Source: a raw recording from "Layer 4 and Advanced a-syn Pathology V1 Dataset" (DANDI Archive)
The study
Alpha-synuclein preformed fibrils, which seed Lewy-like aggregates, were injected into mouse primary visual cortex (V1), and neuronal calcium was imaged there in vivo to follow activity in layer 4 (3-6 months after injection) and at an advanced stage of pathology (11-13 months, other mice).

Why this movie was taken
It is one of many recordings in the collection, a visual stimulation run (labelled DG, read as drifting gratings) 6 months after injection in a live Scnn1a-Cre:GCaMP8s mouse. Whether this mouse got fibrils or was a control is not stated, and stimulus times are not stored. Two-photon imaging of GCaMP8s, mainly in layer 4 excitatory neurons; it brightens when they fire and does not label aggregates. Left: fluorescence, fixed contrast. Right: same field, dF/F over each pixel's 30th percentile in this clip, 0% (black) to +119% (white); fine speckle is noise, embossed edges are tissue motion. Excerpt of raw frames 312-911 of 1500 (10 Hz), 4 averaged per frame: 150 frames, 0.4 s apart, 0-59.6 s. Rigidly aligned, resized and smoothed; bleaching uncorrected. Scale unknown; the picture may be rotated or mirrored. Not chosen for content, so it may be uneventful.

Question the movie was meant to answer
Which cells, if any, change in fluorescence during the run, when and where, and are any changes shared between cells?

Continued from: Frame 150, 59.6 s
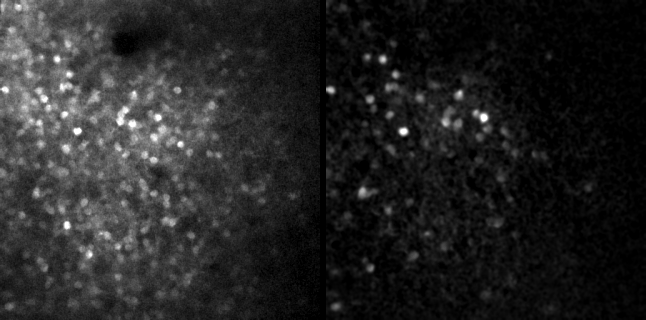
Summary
Layer 4 excitatory neurons in V1 receive thalamic input and excite one another. Spiking admits calcium, which brightens GCaMP8s until it is cleared. Throughout the movie, small scattered sets of cells were active while most stayed near or below baseline. About ten were bright at 0.0 s. New sets followed at 5.2 and 7.2 s, and two central cells held calcium for many seconds, one of them clearly re-firing at 15.2 s. Different cells were active at 16.0 s, then a patch near the centre at 17.2-17.6 s. The dense flank took over at 21.6-28.0 s, and flank and centre flared about a second apart at 33.2-36.0 s. Activity passed below the centre at 41.2 s, returned to the flank at 45.2-48.0 s, and engaged flank and centre together at 55.6-56.0 s; both still held active cells at 59.6 s. Broad neuropil rises recurred irregularly, some of them lifting dense and dim areas by a similar 10-20%. They scale with local brightness, so stray screen light is unlikely to be their main cause; wide neuropil input and focus shift both remain possible. At 36.0, 41.2 and 56.0 s the centre rose clearly more (27-28%), which is better evidence of local activity.

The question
The movie answers it partly. It clearly shows that dozens of neurons change, individually or in small groups: compare the active sets at 0.0, 16.0, 37.6 and 48.0 s. Somatic rises against falling background (25.6, 48.0, 56.8 s) are the most secure. Some changes are shared: a flank pair rises at 33.2-34.0 s and a central trio by 35.2 s, and many cells in both regions join at 55.6-56.0 s. Neighbours often diverge, as at 21.6-23.6 s, so sharing is incomplete. The broad rises are shared across the field, but how much of them is neural is unclear: coherent neuropil fluctuation is known in mouse V1 (PMC5519560), and similar field-wide rises appear in other recordings of this collection, including another mouse. Without stimulus times or treatment, visual drive, tuning and any alpha-synuclein effect cannot be judged.

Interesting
1. Several neurons active at 37.6 s, including two adjacent central cells and several in the dense flank, are active again at 59.6 s: 11 of 19, where about 3 would be expected by chance among the 127 cells measured. Three were also lit at 0.0 s. This could be an ensemble sharing orientation preference or recurrent connections. I am fairly sure of the overlap, not its cause. Test: correlate motion-corrected traces across the full run, against stimulus times and spontaneous activity.

2. At 16.0 s the two central cells, and some flank members of that group, look like dark holes while other neurons fire. They sit at about their own baseline (within 6%) while the neuropil around them is raised 14-19%, so they are silent rather than visibly suppressed. This could reflect opposing tuning or inhibition. Confidence is low, because the image blurs then and a raised surround alone makes holes. Test: neuropil-subtracted tuning curves, plus imaging or silencing of interneurons.

3. One lower neuron is bright in every frame shown, with only 0-15% dF/F. It may be overexpressing sensor, calcium-overloaded or continuously active, which the percentile baseline would hide. The absence of large transients is clear, though its fluorescence often reaches the display ceiling; the cause is a guess. Test: high-resolution imaging of nuclear filling, lifetime imaging, targeted recording and later aggregate staining.

